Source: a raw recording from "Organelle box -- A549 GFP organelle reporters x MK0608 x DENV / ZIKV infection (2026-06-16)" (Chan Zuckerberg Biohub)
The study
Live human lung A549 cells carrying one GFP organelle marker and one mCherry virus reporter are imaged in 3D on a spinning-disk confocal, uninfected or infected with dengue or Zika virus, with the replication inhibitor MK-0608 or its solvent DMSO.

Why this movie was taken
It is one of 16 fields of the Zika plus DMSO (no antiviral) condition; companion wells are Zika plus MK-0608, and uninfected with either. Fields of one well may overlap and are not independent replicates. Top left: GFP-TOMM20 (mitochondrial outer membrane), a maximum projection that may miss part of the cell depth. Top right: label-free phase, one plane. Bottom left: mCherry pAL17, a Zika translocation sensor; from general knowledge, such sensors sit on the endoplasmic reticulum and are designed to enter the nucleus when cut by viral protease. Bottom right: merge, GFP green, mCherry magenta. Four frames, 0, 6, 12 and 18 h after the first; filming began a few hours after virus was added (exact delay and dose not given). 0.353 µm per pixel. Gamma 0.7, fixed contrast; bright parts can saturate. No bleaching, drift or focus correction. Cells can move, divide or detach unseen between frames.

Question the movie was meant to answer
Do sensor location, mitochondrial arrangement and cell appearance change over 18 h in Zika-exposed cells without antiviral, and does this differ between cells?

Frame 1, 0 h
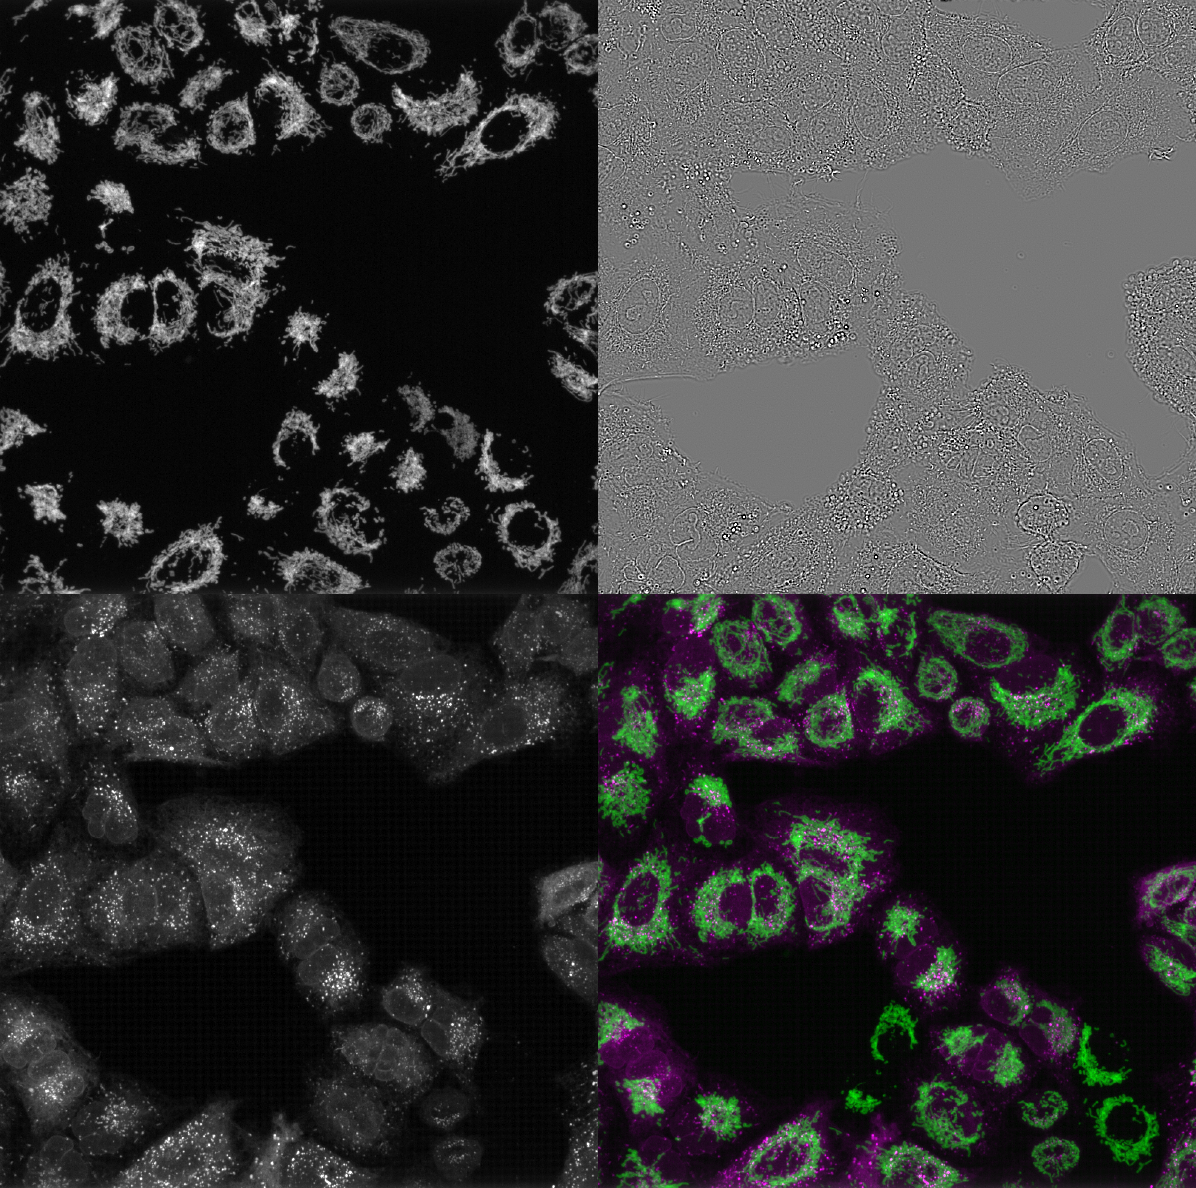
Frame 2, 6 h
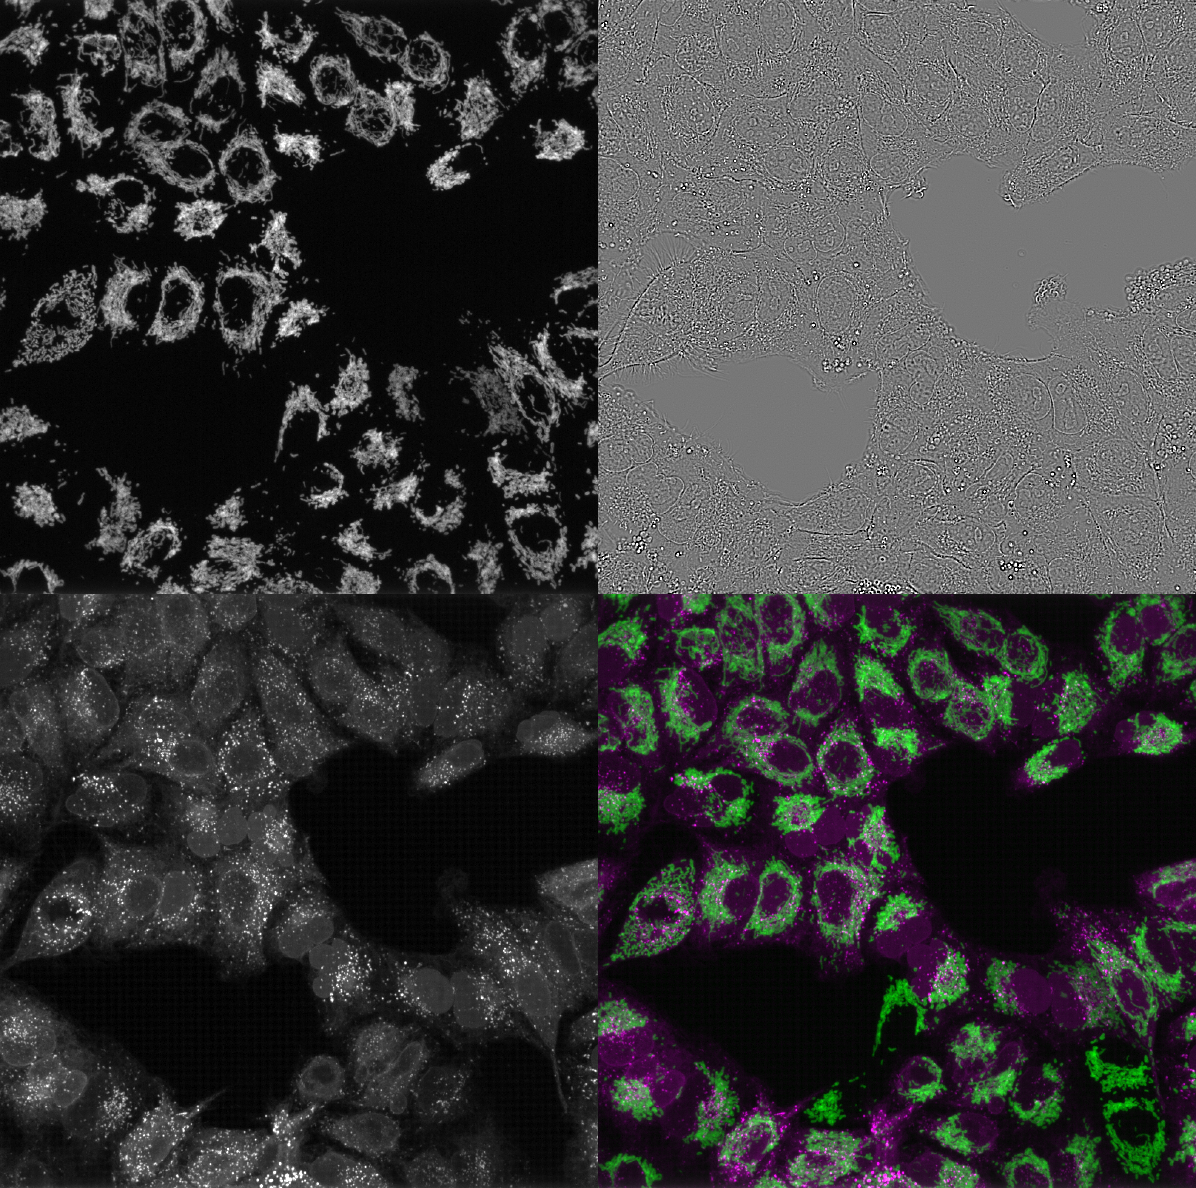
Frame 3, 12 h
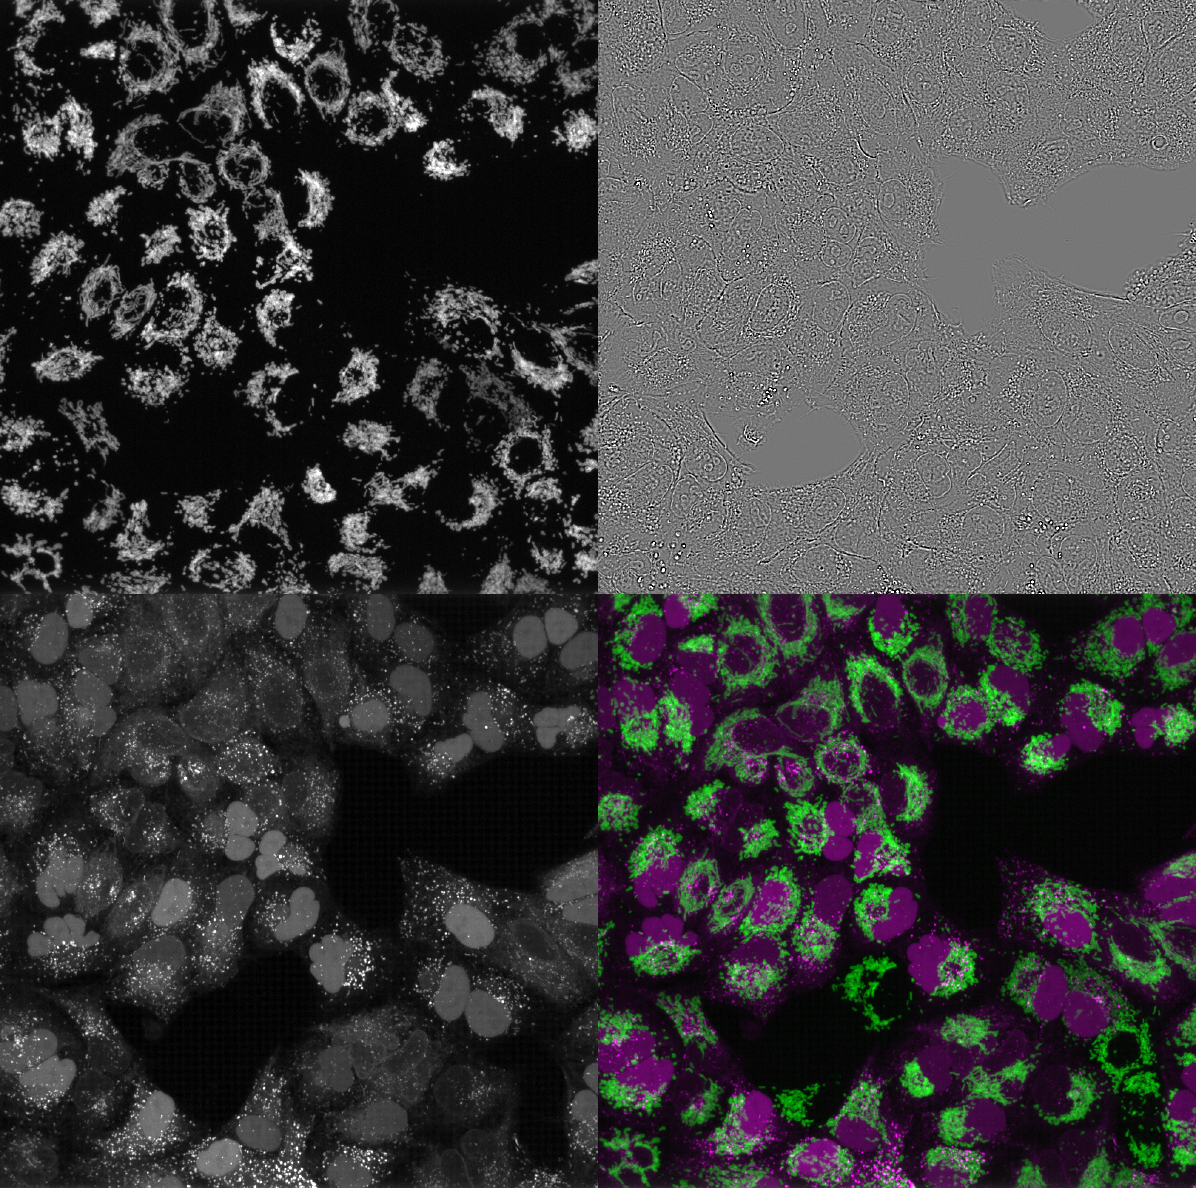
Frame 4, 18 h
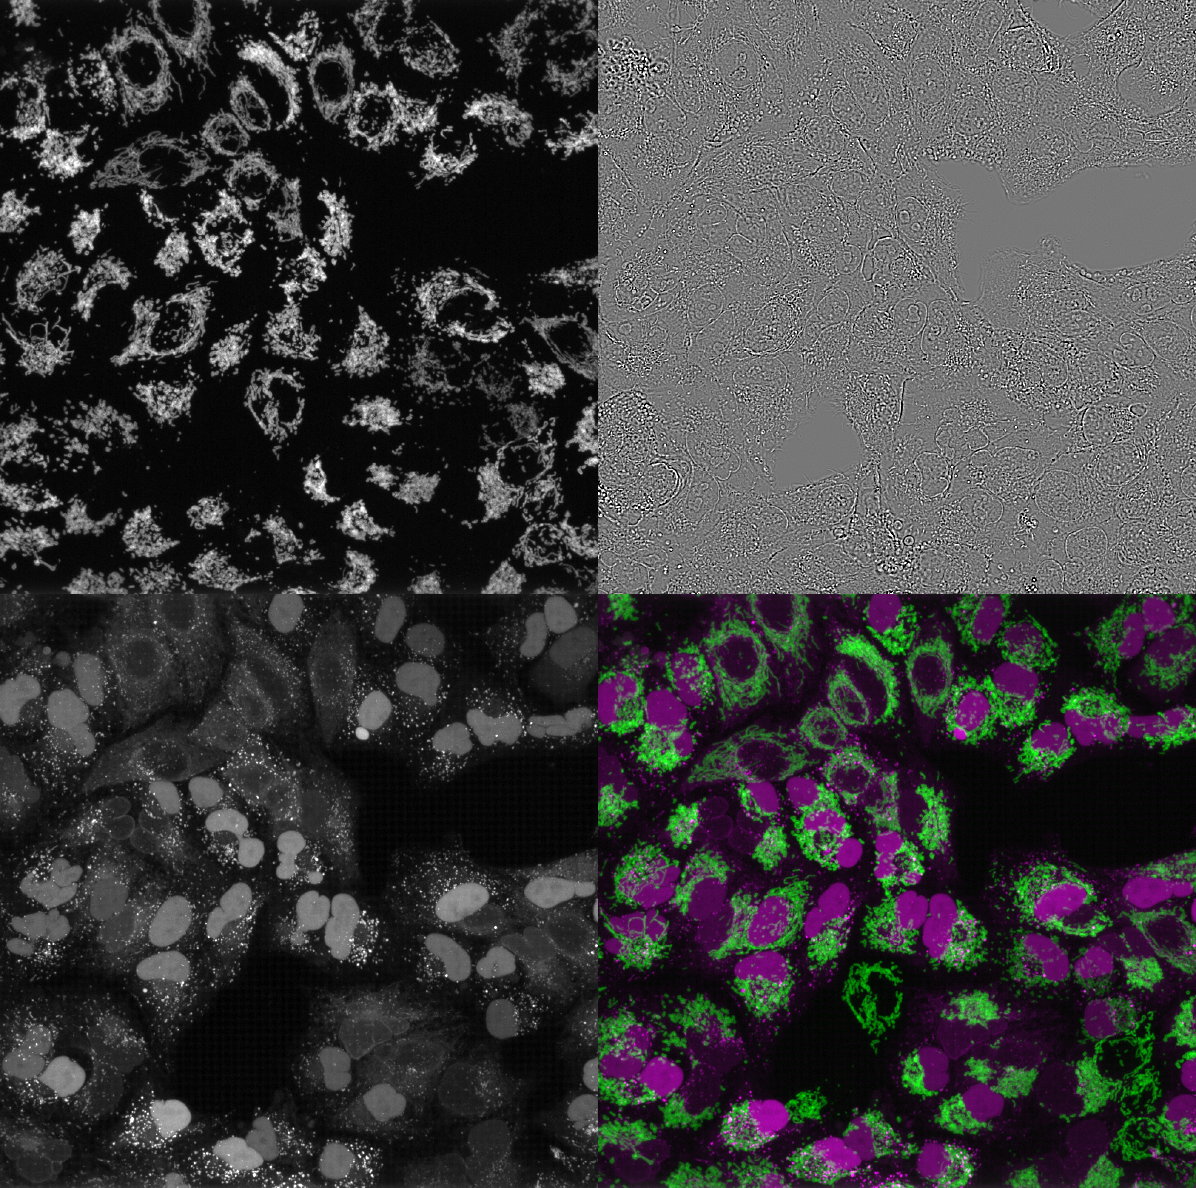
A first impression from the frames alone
A coherent patch of cells keeps sensor out of its nuclei and keeps long, thin mitochondria, with a sharp border to converted neighbours. Frames: at 12 and 18 h several adjoining cells keep sensor in cytoplasmic haze around dark nuclei. Their TOMM20 network is long, thin and often dimmer. Cells touching the patch have bright nuclei and short, granular mitochondria. Knowledge: pAL17 nuclear entry is meant to report Zika protease. Inference: random infection would tend to scatter negative cells, so a patch suggests a shared cause, such as clonal low susceptibility, local interferon protection or simply missed infection. Low uncleavable-sensor expression is less likely because the haze is present. One patch could still arise by chance.

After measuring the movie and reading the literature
Neighbouring cells stay sensor-negative together during Zika exposure
In four filmed fields of one Zika-exposed well, lung cells whose infection sensor had not entered the nucleus tended to sit next to one another, and in one field such a patch of ten cells mostly kept long, thread-like mitochondria; why they were spared or late was not tested.

What cannot be tested comes first: no viral RNA, viral protein, interferon marker or lineage record exists here, so the cause of the patch is inferred only. Proper sister tracing needs frames closer than 6 h.

Zika makes a protease that should release the mCherry sensor into the nucleus. In this field most cells convert between 6 and 12 h or later, but ten adjoining cells in the upper middle do not. At 18 h 10 of 10 have nuclear/cytoplasmic ratios of 0.61-1.11, against a field median of 3.7. The observation is confirmed, with corrections: there is no sensor border at 6 h, dim TOMM20 is not supported, and 11 of the field's 21 dark-nucleus cells lie outside the patch.

Long mitochondrial objects (over 50 px) occur in 8 of 10 patch cells, 2 of 11 other dark cells and 9 of 45 converted cells (p values). Patch networks match or exceed uninfected cells. Elsewhere the link is weak: length is significant in one of three other fields. Cell flatness in a maximum projection could add to the difference.

Are negative cells clustered? I marked 254 cells in four fields at 18 h and shuffled values over fixed positions. Nuclear/cytoplasmic ratio was spatially correlated in 4 of 4 (p 0.0008-0.006), fading by 35-50 µm. All are from one well and may overlap: one biological replicate. Against this, main-field contacts lose significance at looser cut-offs (p 0.065, 0.14), and C5_2 has no unusually large patch. Uninfected cells show no pattern but have little contrast; Zika plus MK-0608 shows it weakly.

Removing one of each putative sister pair weakened main and C5_2 to p about 0.11 but left C5_4 and C5_1 significant. Sisters may contribute, or power was lost. Missed or late infection of neighbours is my preferred account, about 50%. Interferon remains possible, though a dengue study in A549 estimates spread of about 315 µm in an hour. Clonal resistance is possible: patch mitochondria were more aligned at 6 h (p 0.005), but not at 0 h (p 0.96), and the patch was chosen afterwards. Density correlates in one field of four.

The record has no paper. Nearest known is coexistence of infected and protected A549 cells in dengue; Zika-linked mitochondrial fragmentation is published in other cells. What is left as new is modest. Decisive tests: NS3 and IFIT1 staining, short-interval tracking, independent wells.

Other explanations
1. Local interferon protection, about 0.15. For: in A549 with dengue, cells expressing an interferon-response reporter stayed virus-free with rare exceptions (PMC4697809). Against: the same paper estimates interferon spreads about 315 µm in an hour, far more than this patch, which abuts converted cells. Needs IFIT1 stain or JAK inhibition; not runnable.
2. Clonal low susceptibility, about 0.12. For: adjoining at 0 h; higher coherence at 6 h before conversion. Against: post hoc, no difference at 0 h in length or coherence. Needs lineage; not runnable.
3. Local density or colony position, about 0.1. For: C5_4 rho -0.67 between N/C and neighbour number, with converted cells lining the gap. Against: 3 of 4 fields not significant (-0.21, -0.04, -0.20).
4. Infected cells with sensor poorly cleaved or poorly seen, about 0.05 for the patch, higher for the 11 other dark cells.
5. Chance or imaging: clustering itself about 0.05; the coincidence of both traits in one selected patch about 0.15.
Projection: a maximum projection may make thick, compact cells look granular and flat, spread cells thread-like, and merges touching mitochondria into longer objects, so part of the length difference could be cell shape. It is less likely to create N/C clustering, as the ratio is within each cell, but overlapping cells and hand-set nuclei could blur it. Six-hour gaps hide divisions and exchange of cells.

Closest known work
Nearest: PMC4697809 (passages opened): dengue in A549 interferon-reporter cells, live single-cell imaging. Same: infected and protected negative cells coexist. Differs: dengue, no mitochondria; passages seen show no neighbour-clustering test and the model neglects spatial gradients. Left as new: neighbour clustering of sensor-negative cells for Zika in one well, and one patch with retained long mitochondria.
PMC7785723 (passages opened): Zika fragments mitochondria in neural stem and SNB-19 cells in proportion to viral protein. Same: thread-like in negative, granular in positive cells. Differs: cell type, fixed cells, no patches. It cites elongation in Zika-infected Huh7, so shape alone does not prove infection state.
PMC9640912 (passages opened): ER-anchored protease-released nuclear reporter for dengue/Zika. Same sensor logic; no spatial analysis in passages seen.
PMC7290589 (passages opened): interferon pretreatment restricts Zika in A549; bulk, not spatial.
PMC5850402 (not opened): fluorescent live-cell Zika system.
PMC9682998 (not opened): RSV-induced interferon protects A549 bystanders from influenza.

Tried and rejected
Dim TOMM20 as a patch mark: not significant in main, reversed in C5_4 and C5_1. Low sensor expression: cytoplasmic sensor equals that of other dark cells. Density: significant in one field of four. Difference from the start: no N/C difference at 0 or 6 h. Lobed nuclei as an infection mark: also in uninfected A5 and at 0 h. Long mitochondria as a general mark of dark cells: object length significant in 2 of 4 fields (main, C5_4), coherence in 2 of 4 (main, C5_1). C5_2 contacts: p 0.27 at cut-off 1.2, 0.0095 at 1.5, 0.008 at 2.0. D5_1 clustering at cut-off 1.0: p 0.05. One 12 h patch N/C of 3.33 is probably the disk on bright puncta in a small dark cell.

